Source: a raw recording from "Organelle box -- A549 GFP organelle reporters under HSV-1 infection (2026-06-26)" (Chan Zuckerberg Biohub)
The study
Live A549 human lung adenocarcinoma cells, each well carrying one GFP-tagged organelle marker, are left uninfected or given mCherry-tagged herpes simplex virus 1 (HSV-1) at MOI 3 and imaged on a spinning-disk confocal.

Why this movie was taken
It is one of 32 infected fields (wells B4, C4) filmed with this marker, alongside 9 uninfected fields (well A4); it was not chosen for what it shows. This field is from infected well C4. Top left: GFP-tagged ACTB (actin cytoskeleton), a maximum projection that may not span the cells' whole depth. Top right: label-free phase, one plane. Bottom left: the virus's mCherry, which fills infected cells, one plane. Bottom right: Hoechst (DNA), one plane. There are 7 frames, at 0, 3, 6, 9, 12, 15 and 18 h after virus was added; 0.352 µm per pixel. Cells can move, divide or detach unseen between frames. Fluorescence is shown with gamma 0.7 at fixed contrast, and the brightest parts can saturate. Bleaching, drift and focus are not corrected. Fields of one well may overlap and are not independent replicates.

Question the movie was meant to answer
Over 18 h after HSV-1 is added, what, if anything, happens to the actin reporter, cell shape, viral mCherry and DNA stain, and when?

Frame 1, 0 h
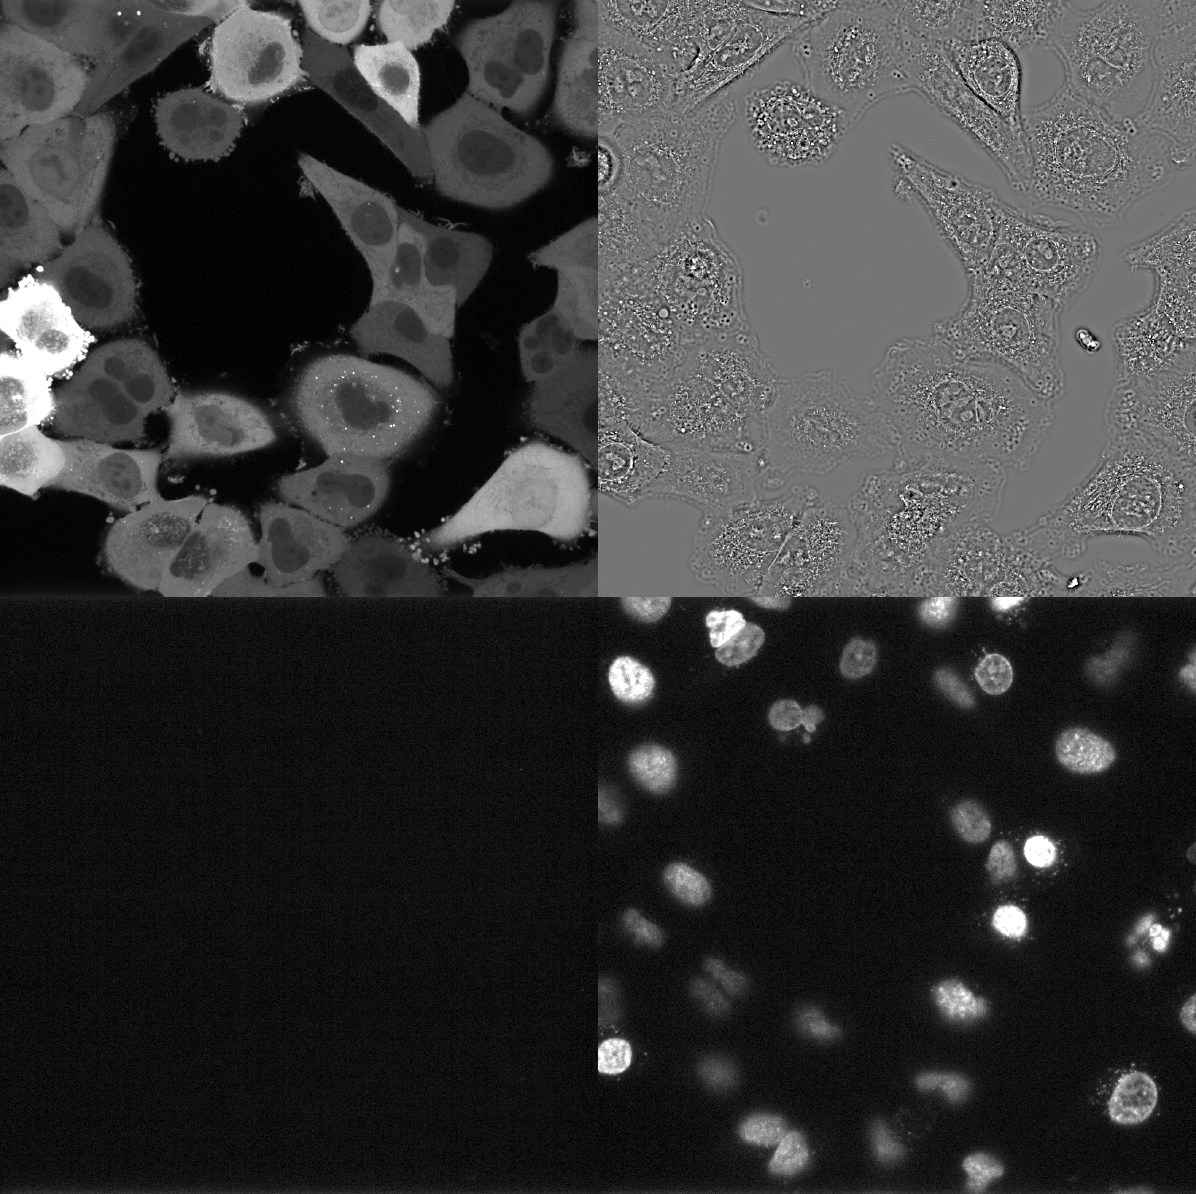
A549 cells are adherent lung epithelial cells. Actin monomers in them exchange with filaments that support the cortex, protrusions, adhesions and contractility, and GFP-ACTB reports both pools. HSV-1 normally fuses with the host cell, sends its capsid along microtubules to the nucleus and expresses its genes there in sequence. At MOI 3, most cells would be expected to receive at least one infectious particle, so the experiment asks how cell shape, actin and DNA change as viral expression builds.

At 0 h no cell shows viral mCherry above background, as expected before the virus has had time to make protein. The cells are mostly flat and spread in loose islands around open substrate. GFP-ACTB is largely diffuse in the cytoplasm and lower in the nuclei, with few distinct stress fibres, suggesting that much of the reporter is unpolymerised or in meshwork too fine to resolve. Small protrusions and blebs line many margins, and one large cell has puncta around its nucleus. Reporter level differs greatly between neighbours, probably reflecting uneven expression.

The population is varied at the start. Several nuclei are lobed or fragmented, and one granular, blebbed cell is partly contracted; lobed and multiple nuclei occur in the uninfected wells too. A few nuclei are very Hoechst-bright, but two of these sit in flat, spread cells with visible nucleoli, so brightness alone does not mark dying cells. These features predate viral expression and should not later be credited to HSV-1.

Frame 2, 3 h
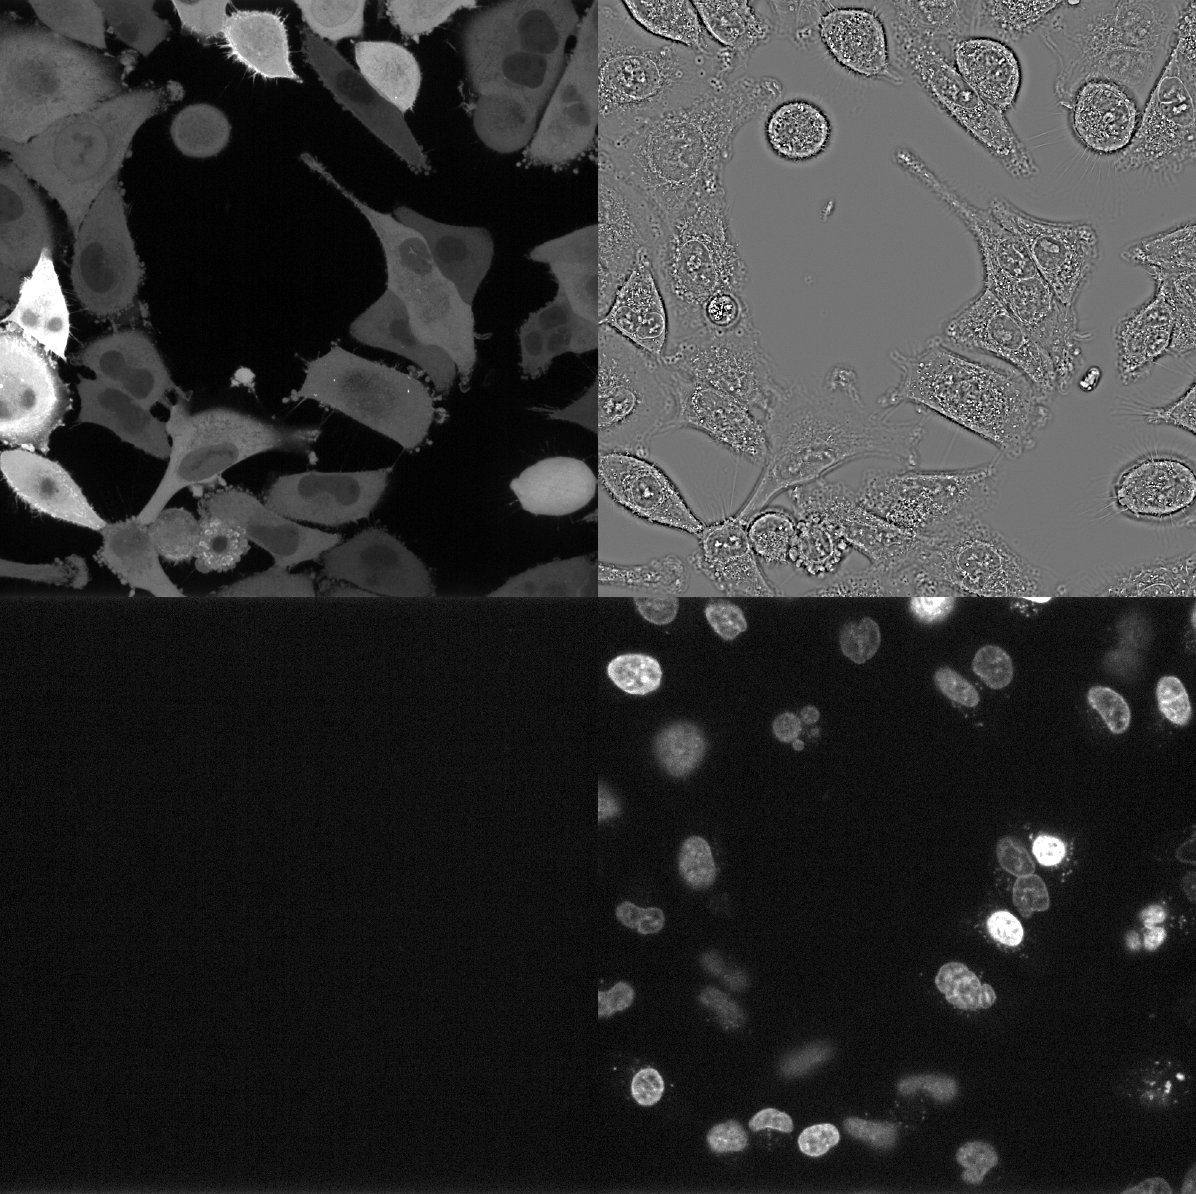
The A549 cells pull in their margins before any viral reporter appears. They cover about 57% of the field, down from 68%, with several newly rounded or narrowed. Uninfected fields do the opposite over the same 3 h, their cells spreading over more substrate, while infected fields in both wells also contract. Early contraction therefore goes with exposure to virus rather than with imaging or time in culture, although the uninfected cells come from a single separate well. Fine actin-containing fibres around contracted cells are probably retraction fibres, left where adhesions held while the body withdrew. In the tailed cell of the central island the tip stays put while the process thins behind it. A neighbour below has extended long processes, so motility continues. GFP-ACTB remains mostly diffuse, without obvious new stress fibres, and the large cell has lost most of its puncta.

The bright cell at the lower right, now a compact ellipse, may have rounded for another reason: its interphase nucleus has gone and a few dense Hoechst bodies remain in the plane, as in mitotic cells of the uninfected well.

Absent mCherry does not exclude entry or immediate-early expression, because reporter protein must accumulate and mature. Most nuclei keep their texture, and lobed ones persist. Near the bottom, one small cell is rounded and strongly blebbed but keeps an intact, textured nucleus, so blebbing need not mean death.

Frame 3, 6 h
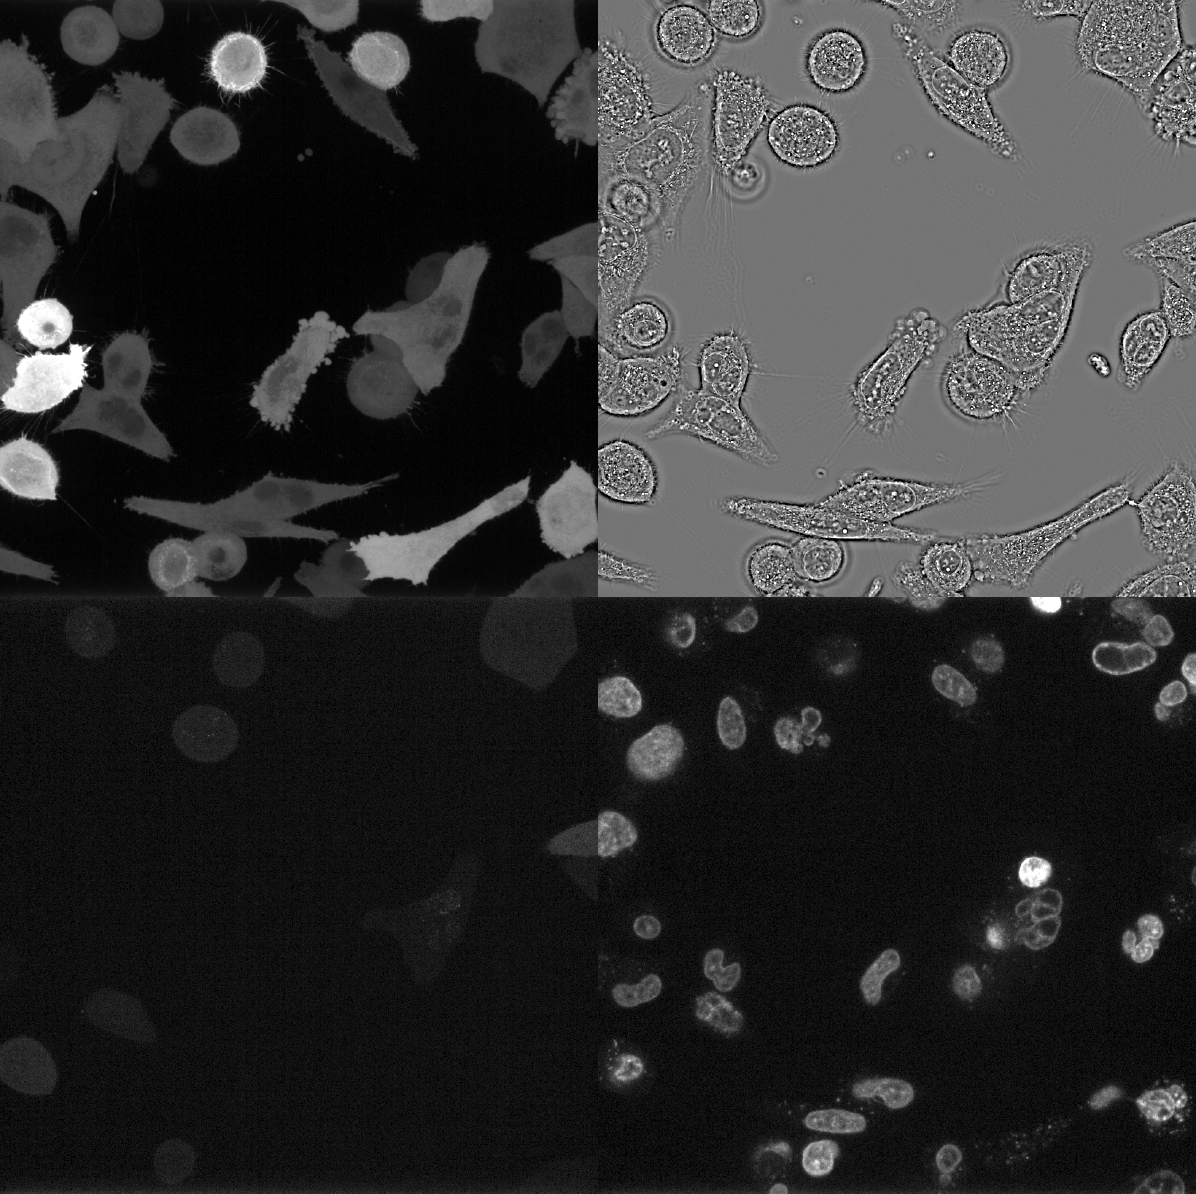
The virus is now making protein in part of this population: faint mCherry fills about a dozen cells, roughly a fifth of the cell area, including several rounded ones and the still-spread large cell at the upper right. The two brightest GFP-ACTB cells at the left edge lack it, arguing against bleed-through. The cell that was already round, with a lobed nucleus, at 3 h is positive too, so it was alive enough to translate. Faint puncta already accompany the diffuse signal around the central cell's nuclei and in a few round cells.

Some chromatin is being pushed aside. Nuclei in the large upper-right cell and in the positive central cell show Hoechst rims around dark interiors, where 3 h nuclei were textured or out of focus. This probably marks growing viral replication compartments.

Many cells have detached from neighbours and contracted, opening the islands; cells now cover about 40% of the field, while uninfected cells have kept spreading. The top-centre cell has a bright actin cortex and radial retraction fibres, suggesting tension as adhesions are lost; one central cell blebs heavily. Rounding and mCherry do not match cell for cell, however: some round or blebbing cells remain dark, so contraction probably precedes detectable expression in them.

At the lower right, where one compact bright cell lay, two bright cells are now joined by a thin bridge, which fits a recent division.

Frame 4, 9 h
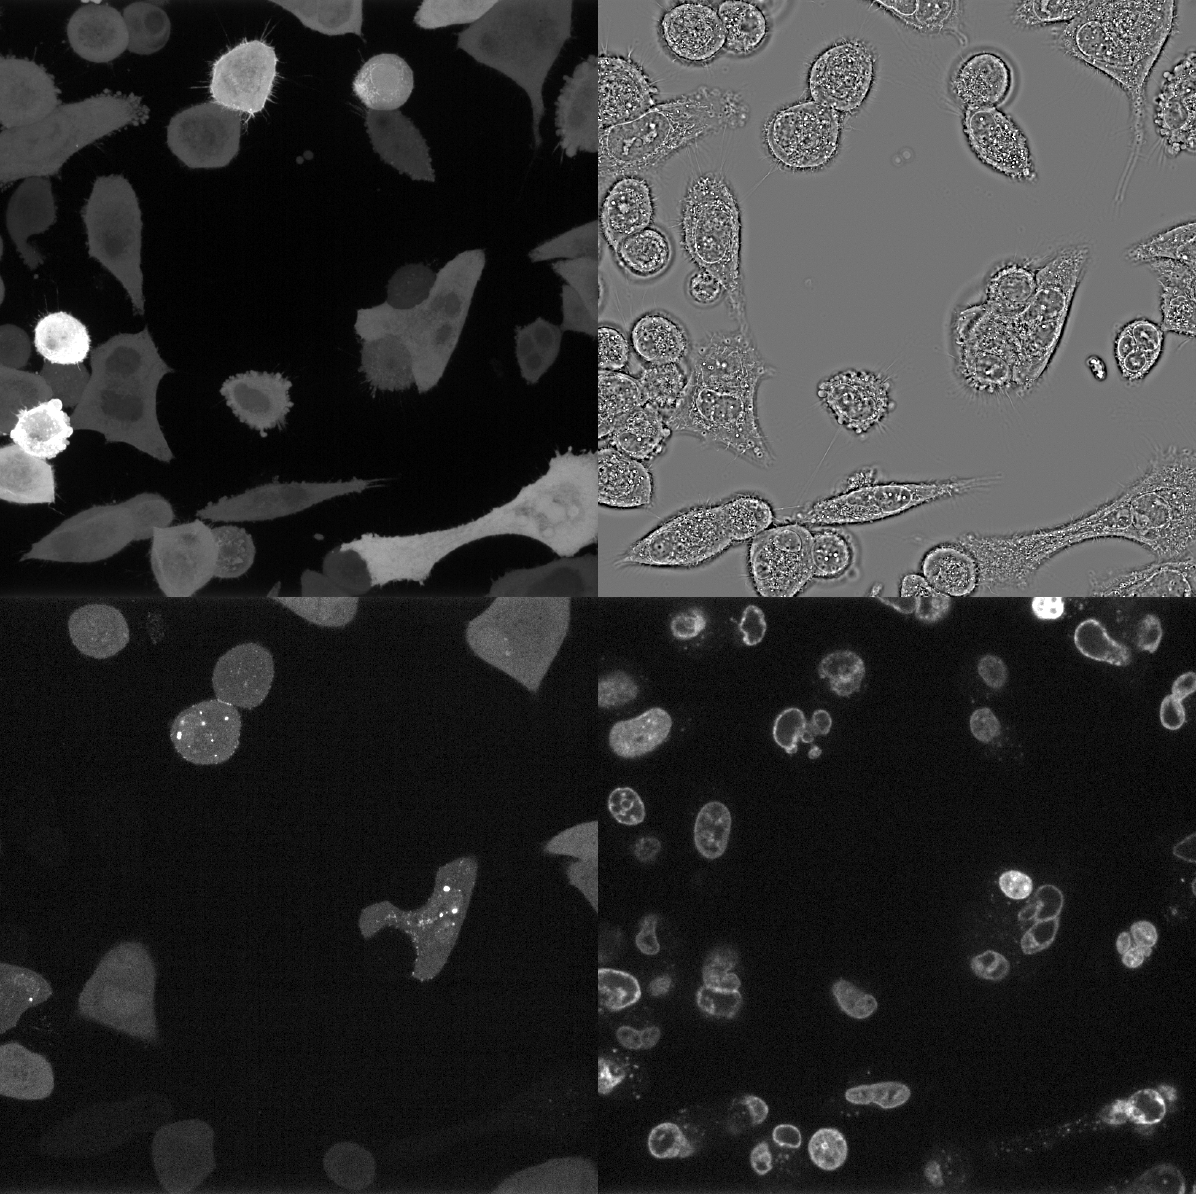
Viral protein output is rising fast and spreading to more cells. The clearly positive cells have brightened, mostly about two- to sixfold, and mCherry now covers about two fifths of the cell area, including a rounded cell near the bottom that was dark at 6 h. The puncta in the central cell and one upper round cell have grown much brighter; they could be concentrated viral protein or mCherry in lysosomes, which the frames cannot distinguish.

Chromatin displacement advances: nuclei in the upper-right, central and lobed-nucleus cells are now mostly Hoechst rims around dark interiors, strengthening the case for expanding replication compartments. A compact cell at the upper left also has a rimmed nucleus while its mCherry is still at or barely above background, so nuclear change can come before reporter is detectable.

Cell shape still does not track mCherry. The central blebbing cell and a very bright actin cell at the left stay contracted while dark, whereas the positive top-centre cell loosens from its sphere and the central cell stays spread. Overall cover holds at about 40%. Two touching cells at the left, one positive and one at background at 6 h, now share one outline and nearly equal mCherry around two lobed nuclei, suggesting fusion, though overlap is possible; the lower nucleus is brighter in mCherry than the cytoplasm. The bridged pair at the lower right has also become one body with clustered nuclei, by fusion or failed separation. GFP-ACTB stays largely diffuse, without new stress fibres.

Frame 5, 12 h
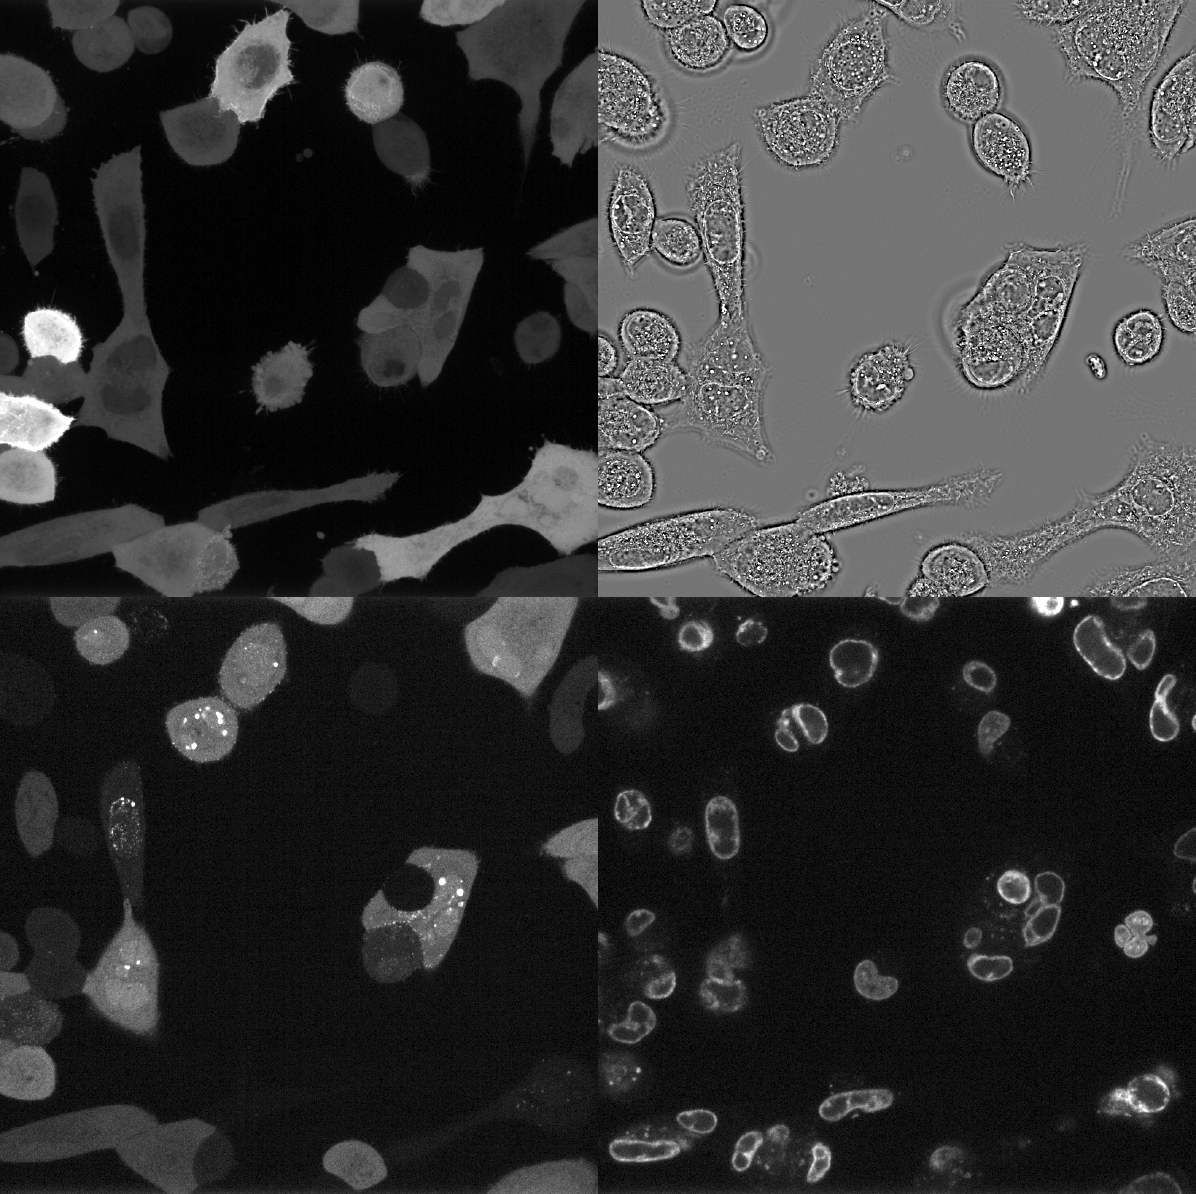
Viral expression now reaches most of the population: mCherry covers about three quarters of the cell area, up from two fifths. Established positive cells have brightened further, and new mCherry appears at the left, in the lower cell of the central island and, weakly, in the upper round cell and around the round, strongly actin-labelled left cell. The elongated left cell combines weak diffuse signal with puncta around its nucleus, a position consistent with endolysosomes or Golgi, though undetermined.

Chromatin displacement spreads too: the top-centre, upper round and elongated left nuclei change from textured to marginated, probably as replication compartments expand. The round cell of the central island gains a Hoechst rim and, in the same interval, a trace of mCherry, so here the two changes cannot be ordered. The blebbing cell stays dark with a filled nucleus.

Shape changes cell by cell rather than as a population. The top-centre cell flattens into a polygon, and a bright left-edge cell loses its blebs and elongates, so their earlier contraction was reversible, but others stay round and total cover is still about 40%. Infected cells do not regain the area they lost, while uninfected cells have nearly filled their fields. GFP-ACTB remains largely diffuse. Two nuclear shadows persist within the suspected fused cell, supporting a shared cytoplasm without showing that the virus caused it.

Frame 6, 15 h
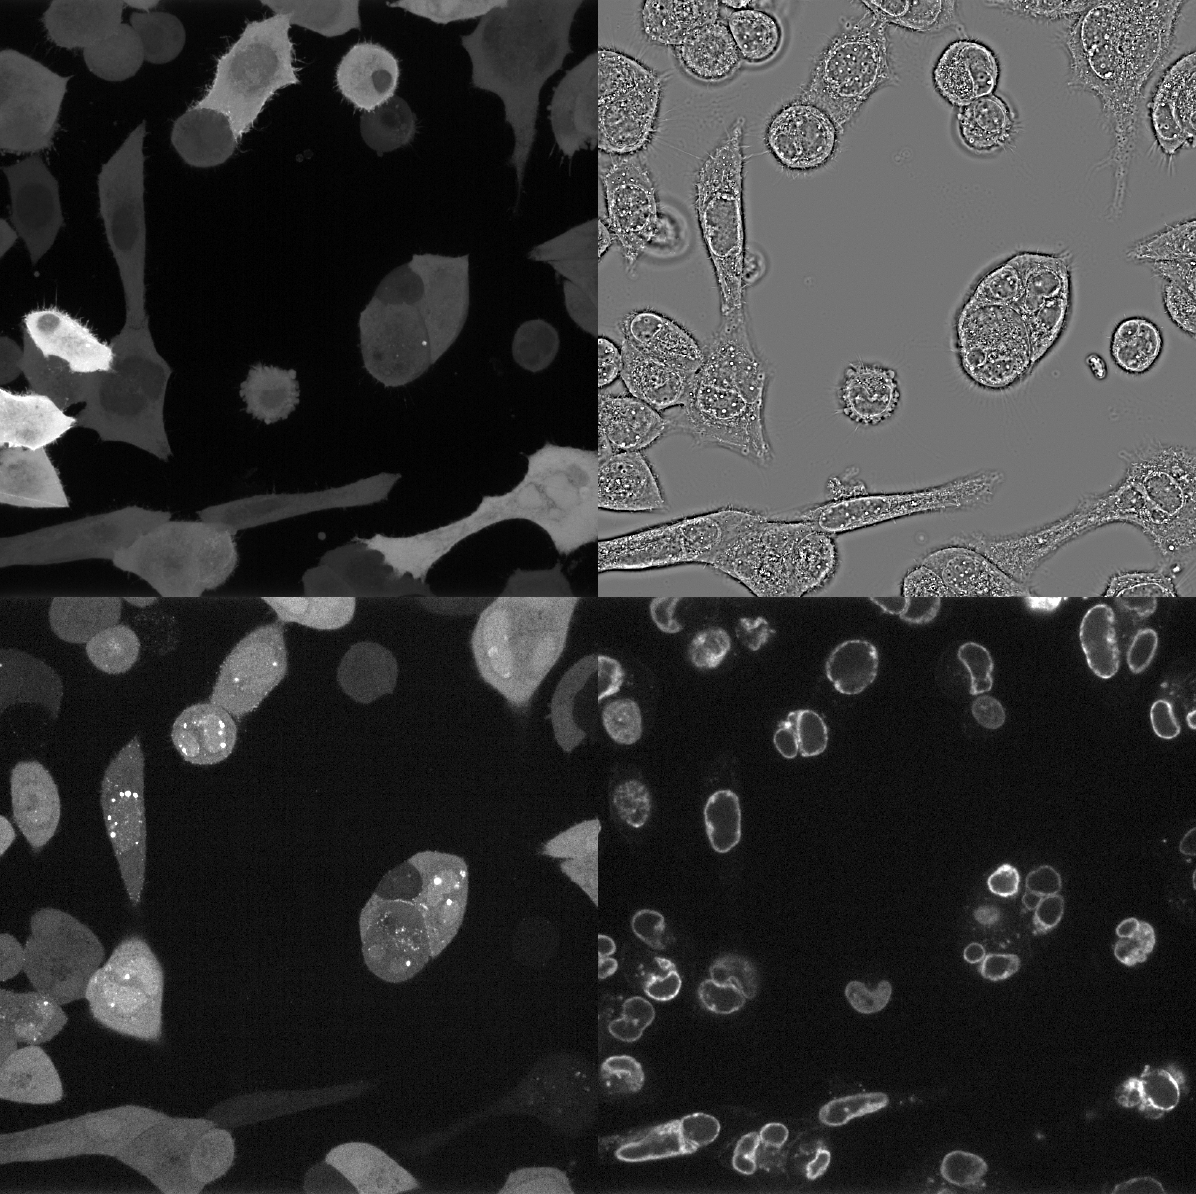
Viral expression builds in late-starting cells. The round upper cell, the spiky, strongly actin-labelled left cell and the round cell of the central island, all only weakly positive at 12 h, brighten clearly. The thin elongated cell above the bottom edge rises from a trace, and the lobed-nucleus cell at the right becomes faintly positive. The blebbing cell stays dark with a filled nucleus, so it may be uninfected, delayed or too compromised to express.

In the round two-lobed cell, the suspected fused cell and the upper-right cell, nuclei are brighter in mCherry than the cytoplasm, by now a strong contrast in the upper-right cell. This may be protein filling nuclei enlarged by replication compartments, or nuclear retention. In the elongated left cell, larger spots join the fine puncta as diffuse signal rises, perhaps by vesicle fusion or aggregation.

Shape still diverges: the central island compacts into a smooth ellipse and the top-centre cell's neighbour rounds up, while left-edge cells spread or elongate. A dark upper cell rounds too. GFP-ACTB stays mostly diffuse.

